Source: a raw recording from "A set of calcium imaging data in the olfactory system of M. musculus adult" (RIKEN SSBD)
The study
In vivo two-photon GCaMP imaging of the adult mouse olfactory system (sensory neurons, their axon terminals in glomeruli, mitral/tufted cells), comparing activity during nasal airflow and during odors at several dilutions.

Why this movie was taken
One recording of many in the odor series, not chosen for its content. Tracheotomized living mouse, olfactory bulb, GCaMP3 in mitral/tufted cells (dendrites in glomeruli, inferred). Odor: ethyl hexanoate 1:100 (from the file label), 12 s exposure; artificial sniffing, one cycle per 0.6 s (inferred). Onset near 55 s is inferred from other trials, so offset would be near 67 s; no stimulus or breathing trace exists. Both panels show the same 322 x 24 µm strip, 0.66 µm per pixel. Top: fluorescence (gray). Bottom: dF/F against 48-53 s; black no change, red +30%, yellow +80%, white +150% or more, blue -25%, cyan -50%. 285 frames, 0.098 s apart, each the mean of 3 scans, covering 48.0-75.9 s of 81 s. Blurred; no motion or bleaching correction, so movement, focus drift or bleaching can mimic signal changes.

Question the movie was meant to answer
Does mitral/tufted fluorescence change around the odor period, in which direction, where and when, and does it follow the sniff cycle?

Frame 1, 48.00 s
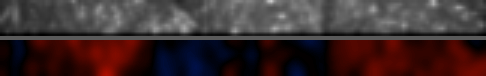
The mitral and tufted cells of this olfactory bulb are in their pre-odor state, already unevenly active while air is pulsed through the nose. Each cell normally sends a primary dendrite into one glomerulus, where axons of sensory neurons sharing one odorant receptor release glutamate onto its tuft. Periglomerular and other interneurons inhibit this exchange, so an odor can excite some glomeruli and suppress others. GCaMP3 reports the resulting calcium, smoothing spikes over several hundred milliseconds. With the tracheotomy separating nasal airflow from breathing, ethyl hexanoate will test how odor input changes activity that airflow alone may already drive, since sensory neurons are known to respond to airflow mechanically.

The strip probably crosses several glomeruli: mottled neuropil with brighter puncta, likely dendrites or small cell bodies, is interrupted by a dark seam that could be a border between them. Calcium is modestly above its baseline mean in two domains, one left of center and one beyond the seam, each roughly glomerulus-sized (about 70-100 µm), while the tissue between sits at or slightly below it. That patchwork suggests glomerulus-wide fluctuation, perhaps one phase of a sniff cycle, but a single frame cannot separate this from spontaneous activity, slow drift or movement.

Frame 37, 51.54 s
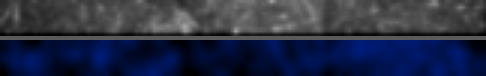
The mitral and tufted cells are still in their pre-odor state, yet calcium in the wedge, the central domain and the domain beyond the seam already pulses at the pace of the artificial sniff. These three rise and fall together, from about 5-10% below baseline to about 10% above it; the wedge peaks at 48.79, 49.38, 49.96, 50.55 and 51.14 s, one pulse every 0.59 s. Nasal airflow is the likely drive: receptor neurons are thought to sense nasal air pressure (PMC8007577), and in other anesthetized mice some tufted cells follow clean-air inhalations (PMC6597857). The pulse is strongest in the wedge and almost absent in the left domain, so movement of the whole strip explains it poorly.

The left domain instead falls from 9% above baseline to slightly below within about 1.1 s, climbs to 13% near 49.6 s, then sinks. That slow, separate rise is probably a spontaneous burst shared by sister cells.

By 51.54 s nearly all the tissue is slightly below baseline, because the three pulsing domains are together in the trough between two sniffs.

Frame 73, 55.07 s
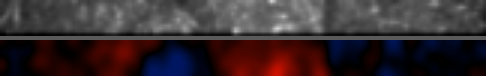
Mitral and tufted cells in the central domain begin to climb out of their airflow rhythm, probably the first sign of excitation by ethyl hexanoate. Until then the wedge, central and far domains keep pulsing about every 0.6 s, sinking some 5-13% below baseline in each trough and returning to about baseline, or at most 8% above it, at each peak. From the trough at 54.98 s central calcium rises within one frame from 2% below to 11% above baseline, and to about 20% around its brightest puncta. Tissue beyond the dark seam gains almost as much but starts lower, so it only regains baseline; the sharp step in level supports the seam as a glomerular border. An upstroke was due here, so the odor may be arriving on the next scheduled sniff. A rise this small is still within the range of earlier airflow pulses, and one frame cannot separate the two.

The left domain is about 5% above baseline, no more than its earlier drift. The wedge is about 5-8% below because its own cycle is near a trough, so nothing here shows odor-evoked suppression.

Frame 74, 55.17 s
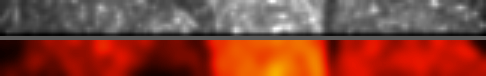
Mitral and tufted cells in every domain are now activated together, as expected if one odor-laden sniff has reached many receptor types. Within a single 0.1 s frame, calcium climbs from 11% to about 47% above baseline in the central domain, from baseline to 26% beyond the seam, from 5% to 20% in the left domain, and from 5% below to 11% above in the wedge. These steps are larger than any single-frame rise during the pre-odor airflow pulses, so added odor drive is more likely than airflow alone. The domain beyond the seam was not clearly late: it began to rise in the same frame as the central domain, from a lower trough.

A rise this abrupt probably reflects synchronized spiking, with each domain's gain set by its receptors' sensitivity or by local inhibition. At 1:100, ethyl hexanoate probably recruits even weakly tuned glomeruli. The puncta brighten in place and the gains are very unequal, which argues against a focus shift, although a spontaneous burst remains possible until the rise persists.

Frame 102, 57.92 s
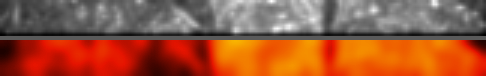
The odor response spreads to mitral and tufted cells of all three large domains and arrives sniff by sniff. Central calcium peaks at 84% above baseline at 55.37 s, then at 110, 93, 83 and 78% at 0.59 s intervals until 57.73 s, falling to about 60% and later 43% in between. The domain beyond the seam follows the same beat, with peaks of 60, 74, 73, 68 and 63%. The left domain is the last to reach its first peak, at 55.56 s, but that peak, 81%, is its largest; by 57.92 s it is down to 28%.

The central and far domains therefore build over two sniffs before declining, while the left declines soon after its first two. Receptor adaptation, known to reduce glomerular responses in other mice (PMC4585128), or interneuron feedback could explain the loss, and its different pace fits glomerulus-specific input better than tissue movement.

The central fall from 83 to 43% between 57.14 and 57.43 s is one of these troughs. GCaMP3 can decay in about 0.2 s in beating heart cells (PMC4630588), so a pause in spiking between sniffs is enough to explain it. At 57.92 s the domains are entering the next trough, at 53, 49 and 28%.

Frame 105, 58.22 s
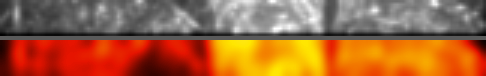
The mitral and tufted cells dip together, then surge again, with the central domain responding most strongly, probably as a new odor-laden sniff arrives. By 58.02 s calcium falls from 53 to 39% above baseline in the central domain, from 49 to 37% beyond the seam, and from 28 to 20% in the left domain. All begin recovering within 0.1 s, and by 58.22 s the central domain reaches about 70%, the far domain 55% and the left only 29%.

This trough is the fourth in a row at 0.59 s spacing, after those at 56.25, 56.84 and 57.43 s, and it continues the rhythm already present before the odor, so sniff-locked drive is now likely. A drop of about a quarter within 0.1 s is not clearly too fast for GCaMP3, and the unequal recovery fits glomerulus-specific input; the central glomerulus's receptors probably remain the most effectively driven. At the far left, one narrow process also brightens without moving from its place, which fits a dendrite being activated better than one shifting position.

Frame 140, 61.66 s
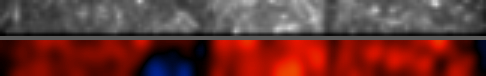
Mitral and tufted cells keep responding in a burst with every sniff, but each glomerulus changes its burst size at its own pace. Central calcium peaks near 80% above baseline on each of the four bursts up to 60.08 s, dropping to about 40-45% between them, and then peaks at only 71 and 64%. The domain beyond the seam fades steadily, from peaks of 60% to about 40%. The left domain, by contrast, is driven a second time: it climbs from about 30% to 63% at 59.00 s and again to 62% at 60.18 s, before sinking to 15% by 61.66 s.

Opposite trends in neighboring glomeruli make movement of the whole strip an unlikely cause and suggest local differences in receptor adaptation, transmitter release or interneuron inhibition. The left domain's recovery shows that adaptation alone cannot describe it.

At 61.66 s the central and far domains, at 25 and 19%, are in a sniff trough, so these low values partly reflect the cycle. The wedge also pulses, with peaks falling from about 34 to 19%, and its low level here is likewise a trough rather than suppression.

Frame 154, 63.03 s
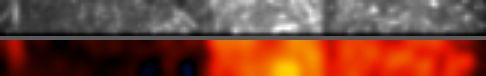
Mitral and tufted cells in the central domain and beyond the seam keep bursting sniff by sniff, while the left domain's response nearly ends. From 25% above baseline at 61.66 s, central calcium reaches 58% at 61.95 s, 49% at 62.54 s and 50% and rising at 63.03 s, falling to 21-23% in between. The far domain follows with swings between about 18 and 40%. The 0.59 s spacing matches the earlier bursts, so sniff-locked drive continues.

The left domain instead drifts from 15% to almost baseline near 62.9 s, with only faint pulses, perhaps through receptor adaptation or interneuron inhibition. The odor should still be present.

The wedge swings in phase, between about 5% below and 14% above baseline, only slightly more than its pulse before the odor. It is therefore probably still following airflow, with little odor drive left. Central calcium loses more than half its rise in 0.3 s, which GCaMP3 could follow if spiking pauses between sniffs, so tissue movement need not be invoked for these falls.

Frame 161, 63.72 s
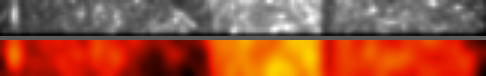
Mitral and tufted cells complete another burst cycle, and the left domain, which seemed almost finished, responds again. Central calcium peaks at 54% above baseline at 63.13 s, falls over 0.3 s to 21%, then climbs over the next 0.3 s to 59% by 63.72 s. The domain beyond the seam follows, from 41% to 19% and back to 37%. Fall and rise take about equally long at this frame rate, so the shape of the cycle does not by itself separate bursting from movement; its 0.59 s spacing and its much larger size in the central domain are the better evidence for sniff-driven firing.

The left domain stays near 10-14% while the others fall, then joins their surge and reaches 30%, its highest level since about 61.4 s. Lasting receptor adaptation alone therefore fits poorly, and variable inhibition or sniff drive is more likely. The wedge moves between about 2% below and 13% above baseline, much as it did with airflow alone. The narrow process at the far left also pulses, from 16 to 39%.

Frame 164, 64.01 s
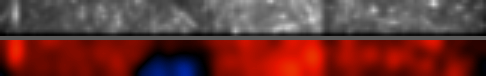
Mitral and tufted cells enter the quiet phase of another sniff cycle, with calcium falling in every domain and no new burst yet. Over 0.3 s the central domain drops steadily from 59 to 25% above baseline, the domain beyond the seam from 37 to 17%, and the left from 30 to 16%. The last trough was at 63.42 s, so another was due about now. Between sniffs, receptor drive probably weakens, perhaps helped by interneuron inhibition, and calcium is cleared.

The wedge loses about 16 percentage points too, ending slightly below baseline. It is not a neutral gauge of movement, because it pulsed by nearly this much with airflow alone before the odor, more strongly than any other domain. Its fall is therefore probably neural as well, while the central domain's loss, twice as large, shows how much the odor has added to the airflow rhythm there.

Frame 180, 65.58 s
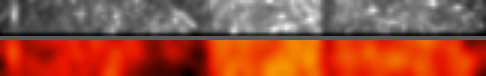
Mitral and tufted cells are still being driven in bursts about ten seconds into the probable odor period, without further steady adaptation. Central calcium rises from 25% above baseline to 52% at 64.31 s, 60% at 64.90 s and 52% at 65.49 s, with lows of 21% and 26% in between, and is at 49% by 65.58 s. The domain beyond the seam follows, reaching 33% twice and then 40%. Every burst falls on the 0.59 s sniff schedule.

The left domain takes part with smaller, later swings: it peaks about 0.1 s after the central domain, at 64.41 s (27%), and is lowest at 64.80 s (15%), when central calcium is already climbing. A signal shared by the whole strip cannot explain that delay. Slower receptor activation, or inhibition that holds back early firing, could shift its phase.

In the last surge all domains rise together. The wedge gains about 19 percentage points against 26 in the central domain, consistent with the airflow-driven pulse it had before the odor plus a little odor drive.

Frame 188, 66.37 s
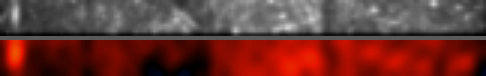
Mitral and tufted cells in the central domain and beyond the seam complete another sniff cycle, while the left domain weakens out of step. Central calcium falls from 49% above baseline to 22% by 65.88 s, rebounds to 49% by 66.08 s, then sinks to 23% as the next trough comes due. The far domain swings less, between 20 and 40%.

The left domain stays at 24-27% through both trough and surge, then falls to 10% by 66.37 s. The wedge is slightly higher now than at 65.88 s, so shared movement or background cannot explain this loss; weaker receptor drive or local inhibition probably does. The odor should still be present.

The narrow process at the far left rises from 20 to 35% by 66.27 s, while its neighbors are already dimming. It peaks 0.1-0.2 s after the central domain but repeats at the same interval, at 65.68 and 66.27 s, so it is probably a late-responding dendrite following the sniff rather than a cell firing independently. The strip has slid by about 1 µm, which could add a little to the change in so thin a structure.

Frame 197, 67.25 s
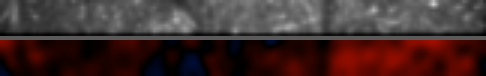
Mitral and tufted cells in the central domain fire one last strong burst, then fall silent, probably because ethyl hexanoate is leaving the nose. From 20-30% above baseline at 66.47 s, central calcium reaches 55-65% by 66.67 s, on the 0.59 s schedule, then falls continuously. It passes 15-25% at 67.06 s, when the trough was due, and instead of surging again reaches baseline by 67.25 s, well below its earlier odor-period troughs.

The domain beyond the seam does keep the beat, peaking near 30%, dipping to about 13%, then edging up to 18%. Their opposite directions make shared movement a poor sole explanation. Central cells have probably lost odor drive, perhaps with inhibition hastening their silence, while weak odor or airflow input still reaches the far glomerulus. The timing fits the inferred offset near 67 s, but one missed burst does not prove it.

The narrow process at the far left fades gradually from 45% to about 10%, which fits calcium clearing after a burst better than a sudden shift.

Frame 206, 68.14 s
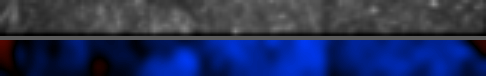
Mitral and tufted cells beyond the seam now fall silent too, and the odor-driven bursting has ended across the strip, which strengthens the case for odor offset near 67 s. Far-domain calcium drops from 13% above baseline to near zero by 67.45 s, so the input that still reached it lasted no more than one beat longer. Another burst was due around 67.9 s, but the central and far domains keep sinking, to about 17% and 13% below baseline by 68.14 s.

The wedge falls to 16% below baseline by 67.65 s, yet still rises briefly to 10% below at 67.94 s, about when the next sniff was due, before sinking again. Airflow pulses are probably continuing and still reach its cells, while the larger odor-driven bursts have stopped.

The central domain, most strongly driven, is now clearly lower than its average just before the odor, while the left stays within about 5% of baseline. That unevenness suggests post-odor suppression, perhaps interneuron inhibition, hyperpolarization after firing or adapted receptors, though focus drift may contribute. Bleaching should not spare one domain.

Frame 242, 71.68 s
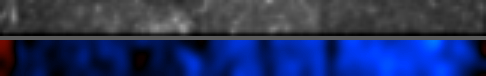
Mitral and tufted cells beyond the seam settle into a silence deeper than their pre-odor level, while the wedge goes on pulsing with each sniff. Averaged over the cycle, far-domain calcium reaches about 20-22% below baseline by 69 s and stays there; the central domain holds at 16-20% below. The wedge still peaks at 68.53, 69.12 and 69.71 s and onward, with swings near 10 percentage points against 13 before the odor. In the central and far domains the same airflow pulse has shrunk to 4-5 points, less than half its earlier size.

Artificial sniffing therefore continues, but these cells respond less to it, which fits lost firing better than bleaching. Interneuron inhibition or adapted receptors could hold them down; in other mice, suppressed mitral/tufted calcium nearly always came with reduced glutamate input (PMC8059884), which favors weaker receptor drive. The strip has slid by about 1 µm, so a focus change remains possible.

Depth does not follow response strength, since the weaker-responding far domain is lowest. The left domain rises to about 7% above baseline at 69.32 s, 12% in its brightest part, and is slightly below by 69.9 s, resembling its spontaneous pre-odor bursts.

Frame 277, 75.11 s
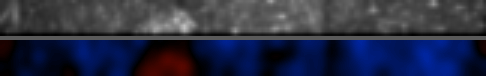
Mitral and tufted cells begin a slight recovery from the post-odor silence, and the wedge's sniff pulse grows. Averaged over the sniff cycle, far-domain calcium stays about 20-22% below baseline until 74.5 s, still dips to 23% below in the 74.82 s trough, then peaks at only 10% below at 75.11 s. The central domain eases from about 15% below baseline to 6% below in the same pulse. Bleaching cannot reverse like this, so fading inhibition or returning receptor drive is likelier, although the strip slides back by about 1 µm over these seconds, and the focus may have returned with it.

The wedge peaks about every 0.6 s throughout, first near 5% below baseline, then 1% below at 74.52 s and 5% above at 75.11 s, about 8% in its lower part. Its brightening therefore comes on the beat, as a stronger airflow pulse rather than a separate spontaneous burst, while the left domain stays slightly below baseline and barely pulses.

The process at the far left returns to near baseline from rises of about 10%. It changes place with the sliding tissue, so its fading cannot be read as falling calcium alone.

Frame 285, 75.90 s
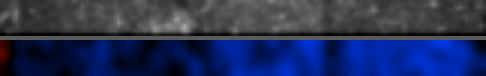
The mitral and tufted cells remain quieter than before the odor, and the last second shows one more sniff cycle. The wedge falls from 5% above baseline at 75.11 s to 9% below at 75.51 s, rises to 1% above at 75.70 s, and is 6% below at the end. The central domain follows from 6% to 14% below, back to 10%, and the domain beyond the seam from 10% to 18% below, back to 13%. The next peak comes 0.59 s after the last, so this shared fall is the trough between two airflow pulses rather than a return to deeper silence.

Averaged over the cycle, the far domain stays about 15-16% below baseline and the central about 11-12%, so the slight recovery reached at 75.11 s holds but is incomplete. The left domain hardly changes, near 6% below, and takes no visible part in the pulse, which argues against dimming of the whole strip. About nine seconds after the probable offset, lingering inhibition or adapted receptors could still hold the central and far domains down, though slow focus drift remains possible.

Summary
Mitral and tufted cells receive receptor-specific input in glomeruli, where interneurons can limit their firing. Before odor (48.0-55.0 s), calcium in the wedge, central and far domains already pulsed every 0.6 s, probably with nasal airflow, while the left domain drifted separately with occasional slow bursts. From 55.07-55.17 s all domains rose together on the next sniff. The central domain peaked at 84% above baseline at 55.37 s and 110% at 55.96 s, the far domain near 74% at 55.96 s, and the left at 81% at 55.56 s. Responses then declined but continued as a burst with every sniff, strongest centrally; the left returned to above 60% at 59.0 and 60.2 s before weakening. The last strong burst came at 66.7 s. Central and far calcium reached baseline by 67.45 s, fitting the inferred odor offset, then sank to about 16-22% below baseline, with slight recovery by 75.90 s. The airflow pulse persisted in the wedge but shrank by more than half in the central and far domains.

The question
The movie answers largely yes. Calcium increases in three large domains, and weakly in the wedge, from 55.07-55.17 s, most persistently in the central one, and collapses around 67 s; frames 55.17, 57.92, 63.72 and 67.25 s show this, and 71.68 s the later decrease. Fluorescence follows a steady 0.60 s cycle before, during and after odor. Peak-to-trough swings grow from about 10 to 30 percentage points centrally and from 12 to 19 in the far domain during odor. Sideways movement of the strip is too small and too poorly matched to explain this rhythm, and three repeat trials of the same field show the same pattern. Without breathing or stimulus traces, locking to the sniff pump and odor causation remain inferred, and focus change could still contribute to the post-odor dimming.

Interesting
1. On the first odor sniff the left domain peaks last (55.56 s), yet that is its largest response, while the central and far domains are largest on the second sniff. Later its swings lag the central ones by about 60 ms, and by about 40-70 ms in repeat trials. Its receptors may adapt faster, or inhibition may delay it. I am fairly sure of the lag, unsure of its cause. A sniff trace and imaging of receptor axon terminals would separate input from inhibition.

2. After odor the central and far domains dim and lose more than half of their airflow pulse, while the wedge keeps most of its own. The far domain is lowest here and in two of three repeats. Adapted receptors or lasting inhibition could do this. I am fairly sure of the lost pulse, unsure of the mechanism. A calcium-insensitive reference fluorophore, blank-air trials and local GABA-receptor blockade would test it.

3. The wedge responds weakly to odor but follows airflow most strongly, and the left domain does the reverse. Receptors or cell types may differ in airflow sensitivity; in other mice some tufted but no mitral cells followed clean air (PMC6597857). Confidence is moderate, since a swing in dF/F also depends on resting brightness. Varying the airflow without odor while imaging receptor axons would test it.

